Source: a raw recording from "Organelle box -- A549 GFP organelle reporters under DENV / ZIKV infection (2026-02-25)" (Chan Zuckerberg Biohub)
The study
Live A549 human lung adenocarcinoma cells, each well carrying one GFP-tagged organelle marker, were imaged in 3D every 6 h on a spinning-disk confocal in two uninfected replicate wells, a Dengue-infected well and a Zika-infected well. Filming began a few hours after virus was added to the infected wells; no dose is given.

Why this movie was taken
It is one field of an uninfected control well (B4), one of 17 control fields with this marker (wells A4, B4), for comparison with 9 Dengue (C4) and 9 Zika (D4) fields. It was not chosen for any event. Left: GFP-tagged ATP1B3, a plasma membrane marker, as a maximum projection that may not span the full cell depth, shown reduced in size with gamma 0.7 and fixed contrast; the brightest parts can saturate. Right: label-free phase, one plane, reconstructed from brightfield. Scale 0.352 µm per pixel. Four frames, at 0, 6, 12 and 18 h after the first; cells can move, divide or detach unseen between them. No channel reports infection, and bleaching, drift and focus are uncorrected. Fields of one well may overlap and are not independent replicates.

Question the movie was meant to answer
Without virus, what do the cells' number, shape and arrangement and the ATP1B3 signal do over 18 h, if anything changes?

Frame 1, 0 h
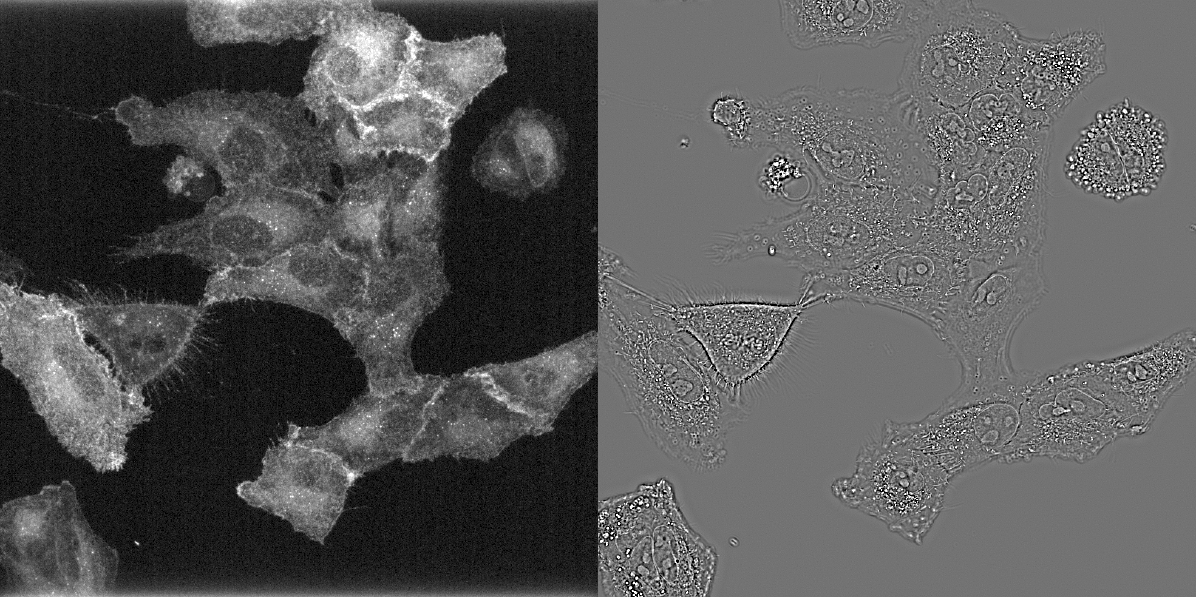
A549 cells, an epithelial line from a lung adenocarcinoma, are growing here as a sparse, unfinished sheet of roughly twenty cells, with open substrate left to spread and divide into. ATP1B3 is the β3 subunit of the Na⁺/K⁺-ATPase. From other work, β subunits help the catalytic α subunit fold, leave the ER and reach the plasma membrane (PMC8192048), where the pump exports three Na⁺ and imports two K⁺ per ATP. With no virus in this well, the series tests what growth, movement and culture time alone do to the cells and marker.

Most cells are flat and well spread, with nuclei and nucleoli clear in phase. ATP1B3 covers their surfaces and is strongest along several cell-cell borders, where two membranes meet and stand edge-on to the projection, so local enrichment is not required. Scattered puncta inside cells are probably endosomal or secretory cargo.

One triangular cell between two neighbours has contracted to steep edges fringed with fine, ATP1B3-bearing processes, probably retraction fibres. It shows no clear nuclear outline, only two small ATP1B3-poor patches about 4 and 7 µm across, so it may be in or near mitosis; thickness and a single phase plane could also hide its nucleus. A flat cell carries a rounded, ATP1B3-bearing knob at the end of one process, still tethered to a long thread, probably a retracting tail. Beside it lies a small granular body with a bleb-like vesicle, probably a dying cell or remnant, so some death exists without infection.

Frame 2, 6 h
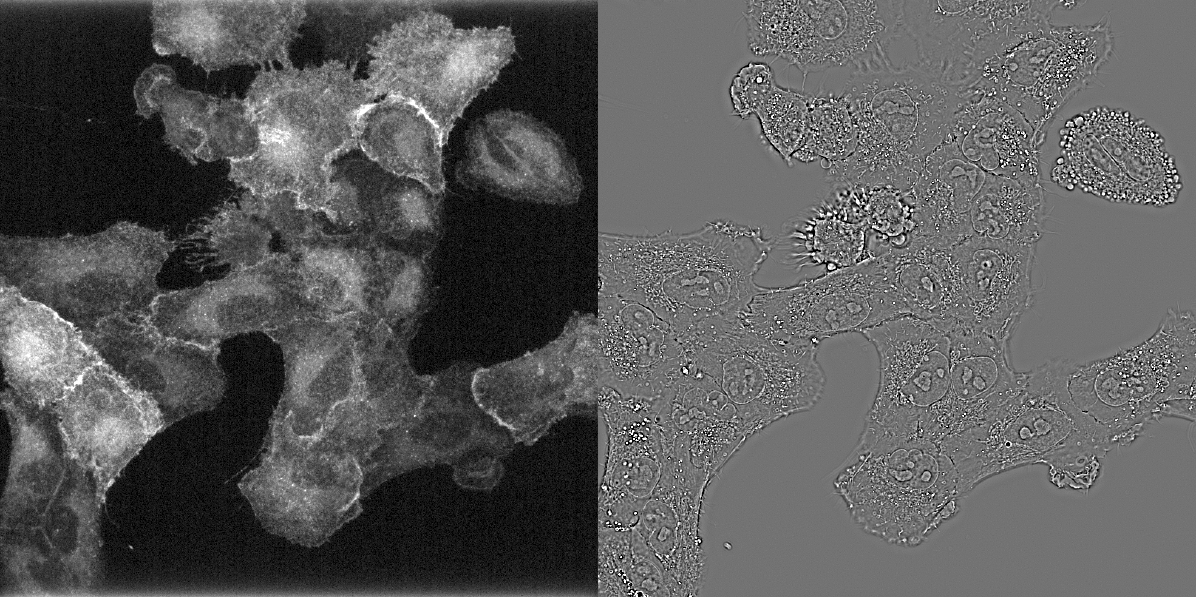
The sheet is spreading and rearranging, and neighbouring islands have joined along an ATP1B3-outlined border that closes much of the gap between them. About 28 nuclei are now in view, up from about 21, through division, migration into the field or both.

The flat cell with the tethered knob appears to have been replaced by two small, compact cells pressed together, one still carrying a curled knob and both with low ATP1B3 signal like the earlier cell. They are probably daughters that have not yet respread, the best sign of division so far, though mitosis fell between frames. The triangular cell and its fringe are also gone. Two flat cells with similarly low signal lie in that area, and two brighter cells share a border where one bright cell had been. Both pairs could be daughters, but 6 h gaps prevent tracing, and the triangular cell could simply have respread or moved.

In the gap, two touching, compact, granular bodies have thick, ATP1B3-bearing processes still reaching the substrate, probably after retraction; they could be dying or respreading after mitosis. ATP1B3 still marks surfaces and contacts and varies between cells, with no shared redistribution. Uninfected cells therefore change shape and contacts substantially within 6 h.

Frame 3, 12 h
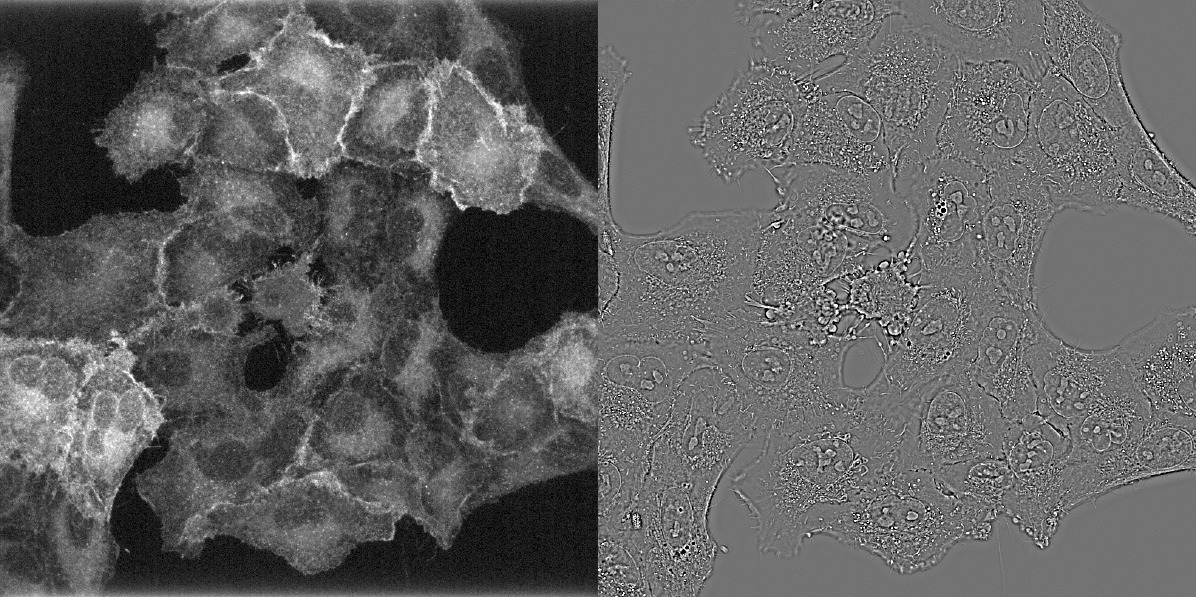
The sheet keeps filling in: cells spread and join across gaps, leaving a former notch as a small hole and fringing a wider bay with smooth, concave edges, probably under tension. About 35 nuclei are now in view, so growth probably contributes, though migration into the field must too. The isolated, thick oval body, which held two nuclei either side of a straight line at 0 and 6 h, is no longer recognisable; it may have joined the sheet, moved away or detached.

Where the two compact neighbours with the knob lay, two flat, adjoining cells now each have one clear nucleus. The pair has probably respread as daughters do after division, although identity was not followed.

In the two bright adjoining cells near the edge of the sheet, ATP1B3 outlines paired or lobed nuclei, probably because some marker lies in the nuclear envelope and ER on its way to the surface. These nuclei already looked notched or lobed at 6 h, so lobed or multiple nuclei in one cell are at least as likely as fresh daughters.

A compact pair, probably the same one, is now hemmed in by neighbours, still granular and anchored by thick processes. Its failure to respread weakens the post-mitotic explanation and favours stress or poor adhesion, yet ATP1B3 still covers it. ATP1B3 continues to outline new contacts, with no shared internalisation.

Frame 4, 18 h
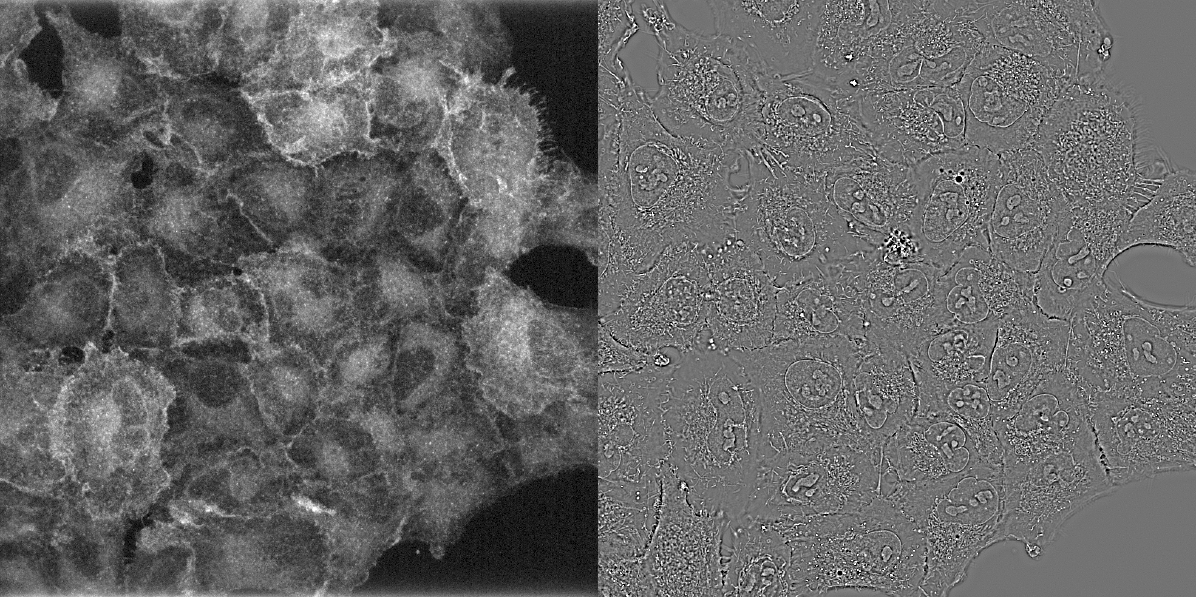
The sheet is now close to confluent: cells cover about nine-tenths of the field, having closed the small hole and most of the open area, while one bay has shrunk to a smaller, smooth-edged opening. About 42 nuclei are in view, many more tightly packed, consistent with proliferation plus movement into the field. Two small neighbours of similar size have matching round, finely granular nuclei on either side of a straight, ATP1B3-rich border; they are probably recent daughters, although their division was not caught.

The compact, anchored pair is no longer recognisable. A small granular cluster lies near its former place, without matching ATP1B3-bearing processes; it is probably a remnant, supporting death over recovery, but the link is untracked.

At one free edge, a bright cell bears many fine ATP1B3-positive processes, either filopodia or retraction fibres. The borders that stood out earlier have been remodelled as neighbours rearranged, while ATP1B3 still covers surfaces and marks selected contacts. Uninfected growth therefore brings crowding, border turnover and probably occasional death, without an obvious shared loss or internalisation of the marker.

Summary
A549 cells spread, adhere to neighbours and proliferate until they nearly cover the substrate. Their membranes carry ATP1B3, a β subunit that, from other work, helps the Na⁺/K⁺-ATPase reach the surface (PMC8192048). At 0 h, about 21 nuclei lay in a sparse sheet with wide gaps, and ATP1B3 covered cell surfaces and was brightest along some contacts. By 6 h, neighbouring islands had joined and about 28 nuclei were in view. By 12 h, about 35 were in a sheet around shrinking openings with smooth, concave edges, probably under tension. By 18 h, about 42 were in a more closely packed, nearly confluent sheet.

Division very probably contributed: one flat cell at 0 h appeared as two compact neighbours at 6 h and two spread cells at 12 h, and a matched pair lay together at 18 h, although no mitosis was caught. The count doubled in 18 h; at the 23.6 h doubling time reported for A549 (PMC7781920), division alone would give about 36, so cells entering the field or counting error must supply the rest. Borders were remodelled throughout. One compact, anchored pair at 6 and 12 h was unrecognisable by 18 h, with granular material nearby, so it probably died.

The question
The movie answers this partly. Each later frame shows more cells and greater coverage, from roughly half the field at 0 h to about nine-tenths at 18 h. Three other control fields, one from this well and two from the other, also filled, from about 45–70% to 80–90%. Cells changed from loose groups with free edges to a packed sheet, with contacts reshaped at every interval. ATP1B3 stayed on surfaces and selected borders, varied between cells, and showed no obvious shared loss or internalisation. Its median signal over the covered area changed by only about 6%, while the brightest 1% fell by about a fifth; the other control fields changed less at the bright end, so this is not a clear trend. Small changes cannot be assigned a cause, because crowding, overlap, projection depth, focus and bleaching also affect the signal. The frames cannot separate division from migration or measure death. One field cannot represent the wells; the other control fields and the infected wells are needed.

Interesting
1. ATP1B3 brightness differs between touching cells, and bright cells often adjoin (0, 6 and 12 h). Inherited expression differences could explain this, as could cell height or membrane folding. The difference is clear; its cause is not. Lineage tracking with surface ATP1B3 staining, normalised to a membrane dye, would test it.

2. Two bright adjoining cells at 12 h have paired or lobed nuclei outlined by ATP1B3, and their nuclei already looked notched or lobed at 6 h. In the other control well, one cell showed several adjacent nuclei in all four frames, so such cells occur without virus. Failed cytokinesis or a deeply lobed nucleus could explain them; fresh daughters seem less likely. Confidence is moderate. Imaging every few minutes with DNA and membrane labels would decide.

3. Compact, fringed cells need not be dying. In another field of this well, two fringed cells joined by a narrow bridge at 0 h, probably finishing division, had flat neighbours with a shared border in their place by 6 h. The compact pair here instead stayed granular at 6 and 12 h, still bearing ATP1B3, then became unrecognisable. The marker may therefore persist on stressed cells, and its presence need not mean health or pump activity. Confidence that the pair died is moderate; the order of events is a guess. Frequent imaging with caspase and membrane-integrity dyes, plus a sodium indicator, would test this.

